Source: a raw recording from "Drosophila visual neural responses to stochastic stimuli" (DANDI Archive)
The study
The authors change ion channel expression in single cell types of the fly motion-detection circuit, image neurons of the optic lobe by two-photon microscopy while living flies view visual stimuli, and ask how the timing of excitatory and inhibitory inputs relates to the speed tuning of motion detection.

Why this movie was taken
It is one of many recordings made to measure visual responses of Mi1, an excitatory medulla input to the light-edge motion detector T4, in control flies and in flies with altered channels. This female overexpresses the potassium channel slowpoke in Mi1. Mi1 axons carry GCaMP6f (brighter when calcium rises; 930 nm excitation). One greyscale fluorescence panel; scale not recorded. The clip is an excerpt (raw frames 3621-4400 of 11577), 4 raw frames averaged per movie frame, about 0.31 s apart, 0-59.69 s, taking the stated 13 Hz as correct (a series header says 3 Hz). Averaging hides faster changes. Frames appear already motion-corrected, so jumps or black margins can occur; bleaching is uncorrected; contrast is fixed. The stimulus shown during the clip is not stored; horizontal stripes or uniform flicker are probably stray stimulus light. The clip was not chosen for its content and may be uneventful.

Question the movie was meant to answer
Does the calcium signal in these Mi1 axons change over the minute, and if so where and with what time course?

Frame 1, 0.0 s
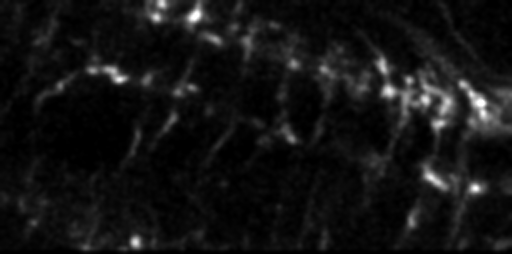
Mi1 neurons are columnar cells of the fly medulla, roughly one per visual column. From other work, each sends a neurite through the medulla with arbors mainly in layers M1, M5 and M9-10. Lamina neuron L1 releases glutamate, which inhibits Mi1. Brightening hyperpolarizes L1 and lifts that inhibition, so Mi1 depolarizes to light increments, calcium enters its terminals, and it releases acetylcholine onto T4 dendrites in M10. Slowpoke is a BK-type potassium channel opened by depolarization and calcium. Overexpressing it probably hastens repolarization and could shorten or shrink Mi1 responses; GCaMP6f reports the resulting calcium, smoothed by its own kinetics and by frame averaging.

Here the neurites run as thin, roughly parallel shafts between layers, consistent with neighbouring columns. Brighter swellings and short branches gather in an uneven band along the upper medulla shown and in patches deeper down, probably arbors and synaptic boutons, although I cannot assign layers with confidence. The shafts are much dimmer, as expected of slender processes holding little indicator. Brightness in one frame mixes calcium with GCaMP amount, neurite thickness and focus, so the brightest boutons are not necessarily the most active. This frame is the baseline: only change over time within the same boutons can show a calcium response.

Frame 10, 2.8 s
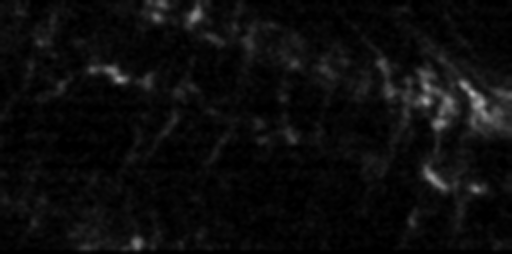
The Mi1 signal falls across nearly all visible neurites. After a shallow dip near 1.2 s and a recovery by 1.8 s, boutons and shafts dim together over about a second and are still falling at 2.8 s. Stray stimulus light changes at the same moment: the background fluctuates until about 2.2 s, then turns steady and faintly striped. The fly's screen has therefore probably switched state, which favours a visually driven loss of calcium in many columns, perhaps because the light increments that relieve L1's glutamatergic inhibition of Mi1 have stopped. A plain drop in light is also possible, since the background settles slightly lower, though scattered fluorescence falls too. GCaMP6f decays fast enough to follow.

A slight movement of the brain out of the focal plane could contribute. The loss is uneven: upper-edge boutons and the bouton beside the oblique branch keep about 40% of their 1.8 s signal, the oblique branch about 60%. Bleaching is unlikely to explain it, because the signal had recovered at 1.8 s. Whether the same boutons recover in place will help separate these readings; slowpoke's contribution cannot be judged without a control.

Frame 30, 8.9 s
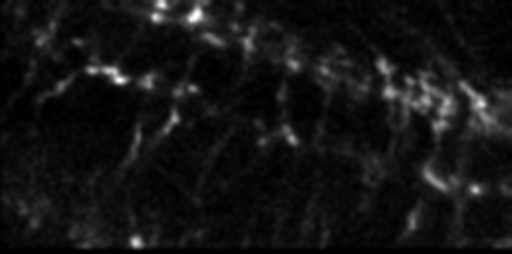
The Mi1 neurites stay dim for about five seconds and then recover in steps: a small rise near 7.4 s, a trough at 8.0 s, then a jump by 8.3 s and a largely bright state by 8.9 s in boutons of the upper band, the deeper branches and several shafts. Because the same boutons return in place, bleaching is ruled out as the cause of the earlier fall.

Stray stimulus light points to a visual cause. Its faint stripes fade near 6.9 s, and between 8.0 and 8.9 s the background swings both below and above its steady level of the dim phase. The screen probably held a steady intermediate light and has begun to flicker. Each brightening would hyperpolarize L1 and relieve its inhibition of Mi1; if calcium rises more to increments than it falls to decrements, flicker raises its average.

Focus also contributes. Far-left branches and the left bouton chain sharpen briefly near 5.2 s while most boutons stay dim, and one far-left bouton peaks near 8.0-8.3 s and has faded by 8.9 s while others keep brightening. The size of the calcium rise therefore remains uncertain.

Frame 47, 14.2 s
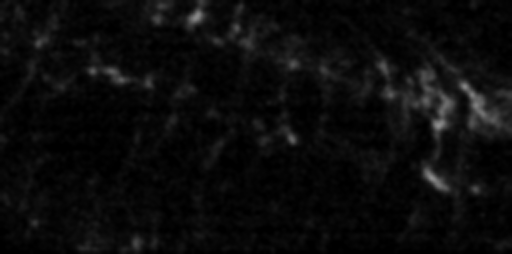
The Mi1 neurites hold their recovered signal for about three and a half seconds, with modest fluctuations and a high point near 12.3 s, then dim within about a second, rebound briefly at 13.5 s in the dense arbors and the branch beside the diffuse mass, and are fainter still at 14.2 s. The stray-light stripes return near 12.2 s and the background stops fluctuating, as at the first fall ten seconds earlier. If this is calcium, the columns probably had drive while the screen flickered and lost it together when the screen became steady, leaving L1's inhibition of Mi1 without the increments that relieve it. Two matching falls hint at a repeating stimulus.

Movement still contributes. At 13.2 s some boutons change outline, and the slender far-left neurite then grows clearer while many others fade, as in the earlier dim phase. By 14.2 s, however, the dense arbors and the left bouton chain have regained nearly their 12.3 s shapes yet keep only about 40% and 30% of that signal. That favours a real calcium fall, probably mixed with a depth shift, which may explain why thin shafts and the deepest bouton nearly vanish.

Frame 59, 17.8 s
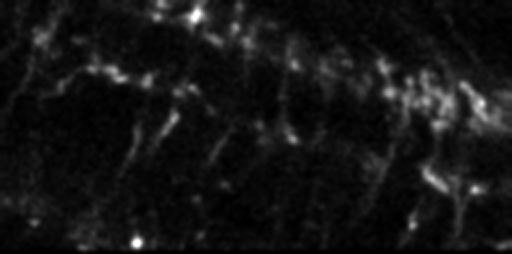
The Mi1 neurites stay dim until about 17.2 s, then boutons in the upper band, the dense arbors, the deeper branches and several shafts brighten together by 17.8 s. The stray-light stripes fade near 17 s, just before this rise, and the background begins to swing again at 17.5-17.8 s. A calcium rise this fast and widespread fits many columns depolarizing at once, probably because a flickering screen again supplies the increments that silence L1 and lift its inhibition; GCaMP6f can follow such a rise.

Depth movement overlaps the dim phase: the dense arbors change outline at 14.8-15.1 s and again at 16.6-17.5 s, when the far-left arbor strengthens while other boutons fade. The small rise at 16.0 s and the loss after it are therefore partly focal. The best comparison is 16.0 with 17.8 s, when the dense arbors and left bouton chain have nearly the same shapes but are about 1.6-1.8 times as bright at the later time. That favours a real calcium increase. It follows the previous recovery by about nine seconds and has the same change in stray light, which strengthens the case for a repeating stimulus.

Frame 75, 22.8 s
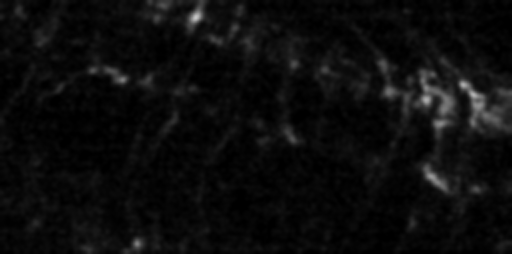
The Mi1 neurites keep a high signal for about four seconds and then dim together, mostly between 22.2 and 22.8 s. The plateau is not uniform. Many neurites dip at 18.2 s, just when the stray light is unusually weak, which could mean that Mi1 briefly followed a darker screen. The dense arbors and the branch below them then brighten to about 19.4-21.2 s, while the upper far-left bouton weakens.

In other work Mi1 answers a full-field flash with a transient calcium rise that settles to a sustained plateau (PMC13211874), so steady light could hold calcium up. Here, however, the background fluctuates throughout the plateau, so ongoing flicker, blurred by GCaMP6f and frame averaging, is the likelier source of drive. The stripes return near 22 s, as the background steadies and calcium falls.

This fall is better evidence for calcium than the earlier ones: the dense arbors largely keep their shapes, and the far-left neurites fade with the rest. A small depth shift remains possible, since the arbor nearest the diffuse mass changes outline. Three falls about ten seconds apart, each starting within about half a second of the return of stripes, strongly favour a repeating stimulus.

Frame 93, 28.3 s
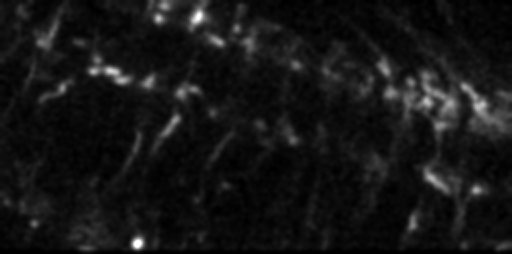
The Mi1 neurites stay mostly dim for about four seconds, with a small rebound near 24.6-24.9 s, then boutons, dense arbors and several shafts brighten together, most steeply between 27.4 and 28.3 s. The stray-light stripes fade near 27 s, shortly before. If this is calcium, many columns regained depolarizing drive at once, probably because flicker resumed and its increments relieved L1's inhibition. Recoveries near 8.9, 17.8 and now 28.3 s each follow the loss of stripes, which ties the rhythm to the visual stimulus, although its content stays unknown.

Depth movement again accompanies the dim phase: at 25.2-26.5 s the dense arbors change outline, and by 26.5 s the far-left arbor and a mid-field shaft grow clearer. Movement can therefore alter single boutons, but it does not by itself explain a rhythm that follows the stray light. The arbors look only moderately alike at 24.6 and 28.3 s, yet most boutons are much brighter at 28.3 s, favouring a calcium rise. The gain is uneven: the left bouton chain and shafts below it more than double, while the branch beside the diffuse mass barely changes. This could reflect different drive between columns or residual focus differences.

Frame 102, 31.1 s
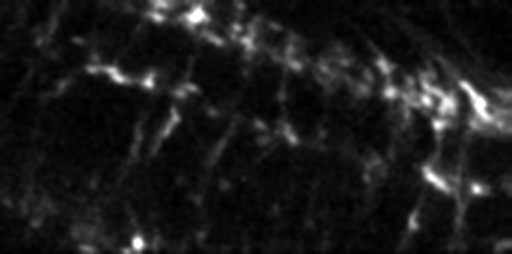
The Mi1 neurites do not hold a uniform plateau: the left bouton chain, the upper-edge boutons and several shafts weaken by about a third from 28.6 to 30.2 s and rebound by 30.8 s, while the dense arbors and the branch beside the diffuse mass barely dip. If this is calcium, excitatory drive faltered mainly in some columns, with GCaMP6f and averaging smoothing the true speed. The stray light is at its weakest in this interval at 30.2 s and strong again at 30.8 s, which fits a darker moment on the screen but also exaggerates the dimming of the whole field. A mid-field shaft is clear at 28.9 and 30.8 s but faint between, so depth movement contributes.

By 31.1 s the dense arbors, the branch below them and its neighbouring bouton are 1.6-2 times as bright as at 28.3 s, in similar shapes, favouring a calcium rise there. The left bouton chain gains little and the far-left arbor fades. The dense arbors also brightened late in the previous plateau. Columns may therefore peak at different times, perhaps because a pattern reaches their parts of the visual field in sequence, though tissue tilt could mimic this. Within a flicker phase, then, calcium is not simply on.

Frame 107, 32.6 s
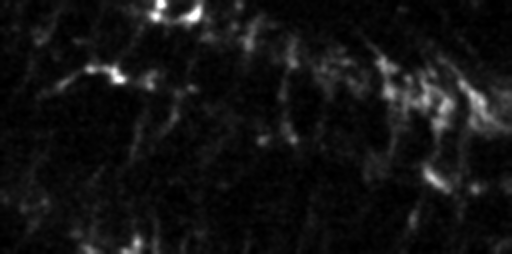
The Mi1 neurites begin a fourth fall, about ten seconds after the third, but this one is strongly mixed with tissue movement. The dense arbors, the branch below them and its neighbouring bouton fade from about 31.7 s and are clearly dimmer by 32.6 s. If this is calcium, these columns are losing depolarizing drive, probably as L1's inhibition returns, and GCaMP6f stretches the decline.

Other neurites do the opposite: the far-left process grows clearer, the two bright boutons at the upper edge become joined by a bright bridge, and the deepest bouton fades as a neighbour appears. A light-driven loss across all columns would not do this, so different parts of the arbors are probably entering the focal plane. The best test is 32.0 against 32.6 s, when the dense arbors look similar but are dimmer at the later time, which favours some real calcium fall. Movement recurring near most falls could be stimulus-evoked motion of the fly, but that is a guess.

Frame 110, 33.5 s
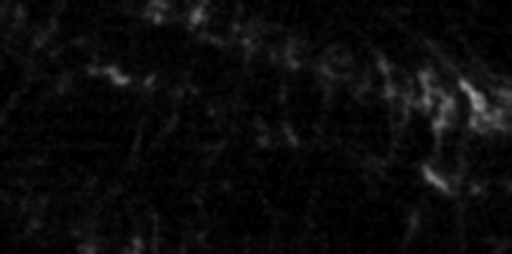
The Mi1 neurites take most of their fourth fall, and this time almost all of them dim together, including the left bouton chain and upper-edge boutons that were bright at 32.6 s. If this is calcium, excitatory drive is now weak across the visible columns, probably because the screen has become steady, as its returning stripes of stray light suggest, and L1's inhibition is no longer relieved. Pumps and exchangers are clearing terminal calcium.

The loss is staggered. The left chain and upper-edge boutons lose about a third of their signal by 32.9 s and another third by 33.5 s, whereas the dense arbors hardly change by 32.9 s and then halve by 33.5 s. The early step includes movement: the bridge between the upper boutons disappears and a different shaft beneath the dense arbors briefly sharpens. The later step is better evidence for calcium, since the oblique branch below the arbors dims while keeping its shape. The branch beside the diffuse mass falls least, perhaps from higher resting calcium, more indicator or thicker neurite. Different response timing between columns remains possible, but focus could also produce this order.

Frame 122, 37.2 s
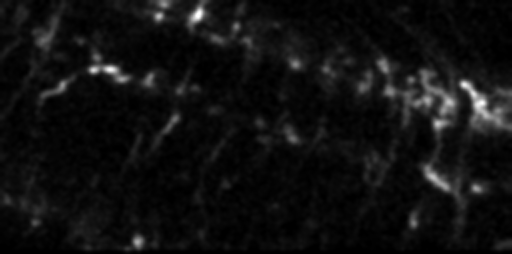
The Mi1 neurites rebound slightly, sink to their lowest state near 36.3-36.6 s, then recover sharply by 37.2 s, when the dense arbors, oblique branch, left bouton chain and upper-edge boutons brighten together. The stray-light stripes fade near 36.8 s, and most of these structures double or triple between 36.9 and 37.2 s. If this is calcium, many columns regained depolarizing drive within a fraction of a second, probably as renewed flicker lifted L1's inhibition. Recovery comes about nine seconds after the last, in step with the stimulus again.

The dim phase is not flat. The left chain and other boutons brighten briefly at 35.7 s while the stripes persist, without a clear cause in the stray light. Movement also interrupts it: at 34.2 and 36.6 s the upper boutons are joined by a bridge and the dense arbors reduce to one thick process, so a neighbouring depth probably entered focus. The two moments resemble each other only loosely, so their difference in brightness is weak evidence about calcium. By contrast, 36.0 and 37.2 s show nearly the same arbor shapes, about twice as bright at 37.2 s, favouring a real rise.

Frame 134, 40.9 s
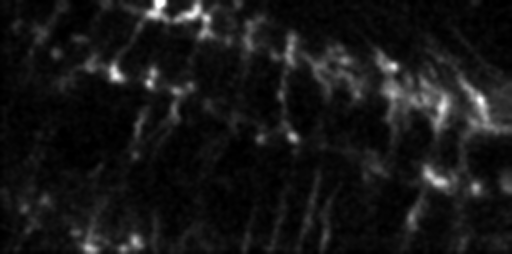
The Mi1 neurites stay in their high-signal phase, and their boutons probably gain calcium near its end, although the brain shifts repeatedly between two depths. At 37.2, 37.8, 39.1 and 40.3 s the left bouton chain and dense arbors share one outline, with only modest changes. At 38.5, 39.7 and 40.9 s a different section appears, with deeper shafts and a cluster of deep boutons.

Within that second section, the upper-edge boutons, the thick dense-arbor process and the branch beside the diffuse mass are about 1.3-1.6 times as bright at 40.9 as at 39.7 s, in closely matching views. This favours renewed depolarizing drive and calcium entry. The stray light fluctuates throughout, as expected if the screen is flickering, and is weak at 38.5 and 40.0 s, near the lower Mi1 values. The cells may therefore be following changes in screen brightness within the phase, but the depth shifts occur at nearly the same moments, so I hold this loosely.

Large depth shifts occur during this bright phase too, so they are not tied to dimming, and motion is a poor explanation for the main rhythm.

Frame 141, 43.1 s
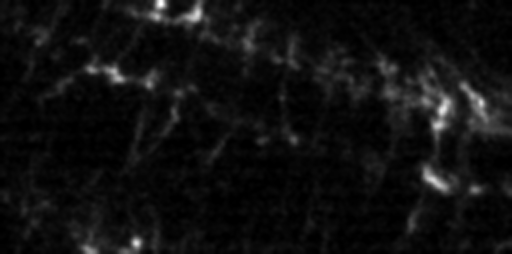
The Mi1 neurites begin a fifth fall, about ten seconds after the fourth. If this is calcium, depolarizing drive is being withdrawn across many columns, probably as L1's inhibition is no longer relieved, and terminal calcium is being cleared. Signal stays high through about 42.2 s, then declines from 42.5 s, just after the stray-light stripes return and the background steadies.

Depth shifts continue, but comparisons within both sections point the same way. The dense arbors have nearly the same outline at 41.5 and 42.5 s, yet they and the branch beside the diffuse mass are about 15% dimmer at the later time. The roughly matching section at 40.9 and 42.8 s also loses signal in upper-band boutons, the mid-field shaft and deep shafts. This favours a real fall.

The decline is uneven: the oblique branch below the arbors changes little, the left bouton chain peaks at 42.5 s with its far-left process, and one dense-arbor bouton sharpens at 42.8 s. Focus probably explains the last two; different column timing remains possible. Five falls about ten seconds apart, each with the same change in stray light, make a repeating visual stimulus the likely cause.

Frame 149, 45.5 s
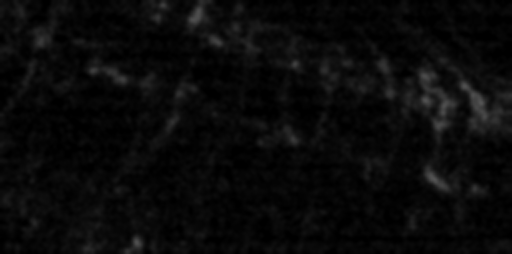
The Mi1 neurites complete their fifth fall, and this one is the clearest case so far for a real loss of calcium. Three pairs of moments show similar sections of the arbors (43.1 and 44.6 s, 43.4 and 45.2 s, 44.0 and 45.5 s), and in each pair the dense arbors, oblique branch, left bouton chain and upper-edge boutons are dimmer at the later time, by roughly a third to a half. A depth shift alone would not do this. With the screen probably steady, L1's inhibition is no longer relieved, depolarizing drive is withdrawn across the columns, and terminals clear their calcium.

The decline is not smooth: signal drops by 43.4 s, pauses or partly rebounds at 44.0-44.3 s, most clearly in the branch beside the diffuse mass, then falls steeply to 45.5 s. The oblique branch and deepest bouton lose most of their signal in this last step. A rebound also interrupted the fourth fall. Because the stray light stays steady through both, the rebounds are not obviously stimulus-driven; a small focus change or internal fluctuation could explain them.

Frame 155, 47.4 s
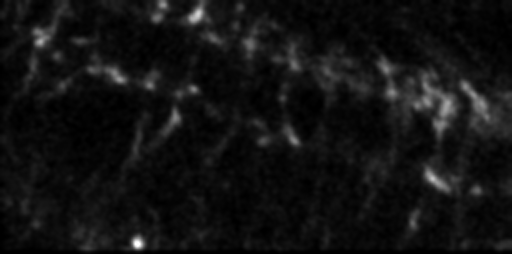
The Mi1 neurites recover for the fifth time, in two steps. Signal climbs from a low at 46.5 s to 46.8 s, pauses at 47.1 s in many boutons, then rises steeply to 47.4 s. The stray-light stripes fade near 47 s and the background lifts by 47.1-47.4 s, so the steep step comes as the screen probably resumes flickering. If this is calcium, many columns regained depolarizing drive as L1's inhibition lifted and calcium channels opened at their terminals.

Depth shifts shape the start: at 46.2 s one dense-arbor bouton and a set of deeper shafts sharpen while the branch beside the diffuse mass fades, and by 46.8 s the far-left process and left chain stand out. The first step, which begins before the stripes have gone, is therefore not a clean response. The last step is firmer. Between 47.1 and 47.4 s the dense arbors double and the oblique branch gains by about half in fairly similar outlines, as do the upper-edge boutons and deepest bouton. The left bouton chain, already partly bright at 46.8 s, gains less, through different column timing or residual focus.

Five recoveries about ten seconds apart, each following the loss of stripes, tie the rhythm to the stimulus.

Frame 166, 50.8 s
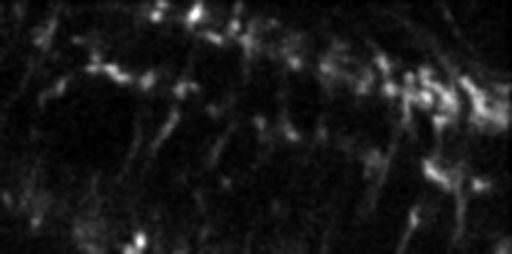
The Mi1 neurites hold a fifth high-signal phase, but it starts unsteadily: the dense arbors, oblique branch, left chain and upper-edge boutons lose about a quarter of their signal at 48.0-48.3 s, recover by 48.6 s, and the dense arbors dip again at 49.5 s before brightening. The stray light drops sharply at 48.0 s and is low again at 49.2-49.5 s. If this is calcium, Mi1 may have followed darker moments of a flickering screen, with L1's inhibition strengthening and lifting, but this match is only suggestive.

The second dip mixes with a depth shift: deeper shafts sharpen at 49.2-49.5 s, and the deepest bouton fades. Those two moments show similar sections, and the dense arbors are about 15% dimmer at the later one, while the upper-edge boutons hardly change.

The rebound is firmer. The arbors have nearly the same outline at 48.0 and 50.2 s, yet the dense arbors, oblique branch and deepest bouton are 1.4-1.9 times as bright at 50.2 s, favouring added calcium. By 50.8 s the branch beside the diffuse mass gains most, while the left bouton chain barely changes; focus or column timing could explain this.

Dips occurred in earlier high phases, but at different delays after recovery, so they do not show a repeated sequence.

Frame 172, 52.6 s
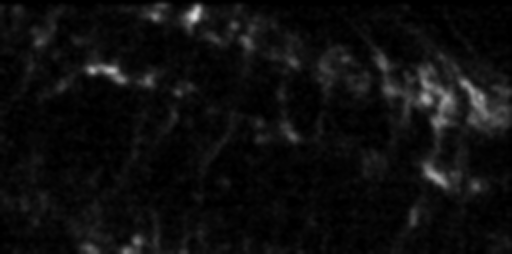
The Mi1 neurites begin a sixth fall, about ten seconds after the fifth, and matched sections favour a real loss of calcium. The stray-light stripes return at about the same time, near 52.3-52.5 s, and the background steadies. With flicker probably ending, L1's inhibition is no longer relieved, drive is withdrawn across many columns, and pumps and exchangers clear terminal calcium. Most boutons peak at 51.1 s. The arbors keep nearly the same outline at 51.1, 52.0 and 52.3 s, yet the dense arbors have lost about a fifth of their signal by 52.0 s and a third by 52.3 s; the branch beside the diffuse mass follows slightly later. A different section, shared by 51.4 and 52.6 s, shows the same loss, including in the oblique branch and its neighbouring bouton. The steep part takes about 0.6 s, which GCaMP6f can follow.

The decline is uneven: mid-field shafts nearly vanish by 52.6 s, while the left bouton chain keeps much of its signal. That chain also stayed bright at 42.5 s as the fifth fall began, so its columns may lose drive later, though residual focus differences could mimic this.

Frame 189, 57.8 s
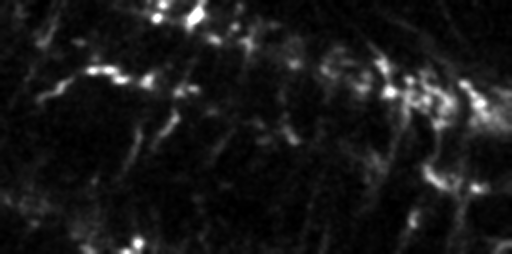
The Mi1 neurites finish their sixth fall and recover sharply, about ten seconds after the previous recovery. The low persists to 57.2 s; by 57.5-57.8 s the dense arbors, oblique branch, left bouton chain, upper-edge boutons and several shafts brighten together. The stray-light stripes fade near 57.1 s, immediately before. If this is calcium, many columns regained depolarizing drive within about half a second, probably as renewed flicker lifted L1's inhibition.

Matched sections support calcium best in the recovery: the dense arbors have similar outlines at 54.5 and 57.8 s but are about 1.75 times as bright at the later time. Between 53.5 and 56.9 s they dim by about a quarter and the branch beside the diffuse mass by nearly half, while the left chain and upper-edge boutons are already low and do not change. Shafts sharpening at 55.4 s show that depth shifts continue.

The fall is staggered: the left chain and upper-edge boutons are low by 53.5 s, while the dense arbors dip by 53.8 s, rebound at 54.5 s and then fade. This weakens my suggestion at 52.6 s that the left chain loses drive later. Six recoveries about ten seconds apart, each just after the stripes fade, make a repeating visual stimulus very likely.

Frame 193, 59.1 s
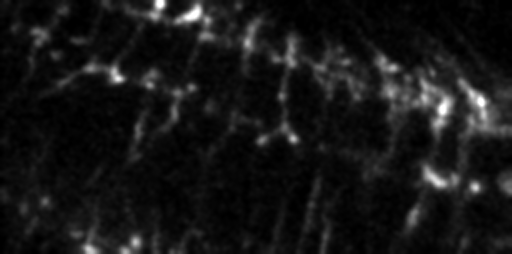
The Mi1 neurites hold their sixth high-signal phase, with no clear further calcium change. From 57.8 to 58.5 s the dense arbors, oblique branch and left bouton chain keep similar outlines and fluctuate only modestly, as expected if depolarizing drive to these columns is sustained.

By 58.8-59.1 s a depth shift dominates. The left chain and the near side of the dense arbors fade, while one thick arbor process, deeper shafts and a forked mid-field neurite sharpen. Such opposite changes argue against a common calcium response. The slight dimming at 58.8 s could be a dip like those in some earlier high phases, but the shift hides it.

The shift also shows clearly one shaft linking the upper band to a deeper pair of boutons, which fits a Mi1 neurite with arbors in two layers.

Over the minute, Mi1 calcium probably rose and fell about every 10 s across most visible columns, low while the stray light was steady and high while it fluctuated. This timing makes the visual stimulus the likely main cause. Movement alters individual boutons, and slowpoke's effect cannot be judged without a control.

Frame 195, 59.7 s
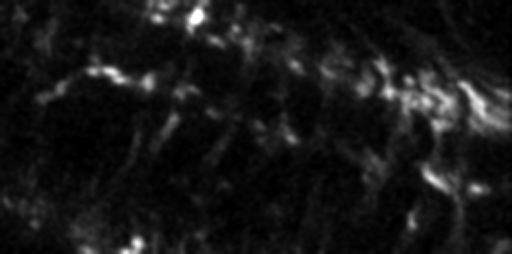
The Mi1 neurites show no common calcium change in the last 0.6 s; the brain moves in depth again while they stay in their high-signal phase. The left bouton chain brightens and joins into a continuous process by 59.7 s, whereas the forked mid-field neurite fades to isolated spots and the deep shafts beside it disappear. The brightest spots in the dense arbors and the branch beside the diffuse mass weaken, as finer strands emerge around them. A shared gain or loss of depolarizing drive would not produce such opposite changes, so the chain's fading at 58.8-59.1 s was probably focal too.

At 59.4 s the thin shaft between the dense arbors and the oblique branch below is again clear. It has been visible at many moments since the start of the clip, fading with the rest in dim phases, which supports the idea that these arbors belong to one Mi1 neurite and that their frequent joint brightening partly reflects shared drive; overlap of two neurites is still possible. The clip ends before a seventh fall could test the roughly 10 s rhythm.

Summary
Mi1 neurons carry light-increment signals through the medulla. From other work, brightening reduces L1's glutamatergic inhibition (PMC8967382), Mi1 depolarizes, calcium enters its terminals, and acetylcholine is released onto T4. Overexpressed slowpoke probably speeds repolarization, but this recording has no usable control.

Boutons and shafts across most visible columns alternated between low and high signal with a period of about 10 s. The rhythm matched stray stimulus light. For about 5 s the background was steady and faintly striped and Mi1 was low; for the next 5 s the stripes vanished, the background swung above and below its steady level, and Mi1 was high. The screen was therefore probably steady, then flickering, in turn. Flicker would repeatedly relieve L1's inhibition, and if Mi1 calcium rises more to increments than it falls to decrements, its average would climb. The stray light does not reveal the pattern shown, and a difference in mean brightness could contribute.

The brain also shifted repeatedly in depth, in both phases, changing which neurites were in focus. Signal was high again at 59.7 s, so bleaching does not explain the falls.

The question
Yes. Mi1 calcium probably rose and fell six times, across most visible neurites. Falls began within about a second of the stripes returning (near 2, 12, 22, 32, 42 and 52.5 s). On average the brightest neurites fell to about 40% of their peak over roughly 3 s. Recoveries passed halfway about 0.3-1.3 s after the stripes faded (near 7, 17, 27, 37, 47 and 57 s), and signal then crept up through the phase. The low level was about a third of the high level in the upper-edge boutons, somewhat under half in the dense arbors and left chain, and about half in the oblique branch and the branch beside the diffuse mass. The period would be longer if the 3 Hz header is correct.

Matched sections support calcium: dimming at 12.3-14.2, 44.0-45.5 and 51.1-52.3 s, brightening at 16.0-17.8, 36.0-37.2 and 54.5-57.8 s. Depth shifts leave single-bouton amplitudes and column timing uncertain.

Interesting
1. The relation to the stimulus may depend on channels. Two other slowpoke flies were also higher while their stray light fluctuated (about 1.3 and 2.5 times, against 2.2 here). Two flies expressing the sodium channel NaChBac were not: one was lower and one unchanged. Stray light could not be read in the single control. With so few flies and unknown stimuli, confidence is low. Align stimulus logs and compare genotypes with controls.

2. High phases had dips, some coinciding with weak stray light (18.2, 30.2, 48.0 s), as if Mi1 followed darker moments. The dips differed between phases, so they do not show a repeated sequence. Confidence is low, because frames are averaged and depth shifts overlap. Test with unaveraged frames and the stimulus trace.

3. The branch beside the diffuse mass kept more signal in lows, and the dense arbors rebounded at 13.5 and 54.5 s while stray light was steady. Resting calcium, timing, thickness or focus could explain this. Confidence is low. Add a calcium-insensitive red marker and volumetric imaging.

4. A thin shaft links the dense arbors to the oblique branch through much of the clip, so both may belong to one Mi1 neuron. Confidence is moderate. Label single Mi1 cells and compare their layers, with and without extra slowpoke.

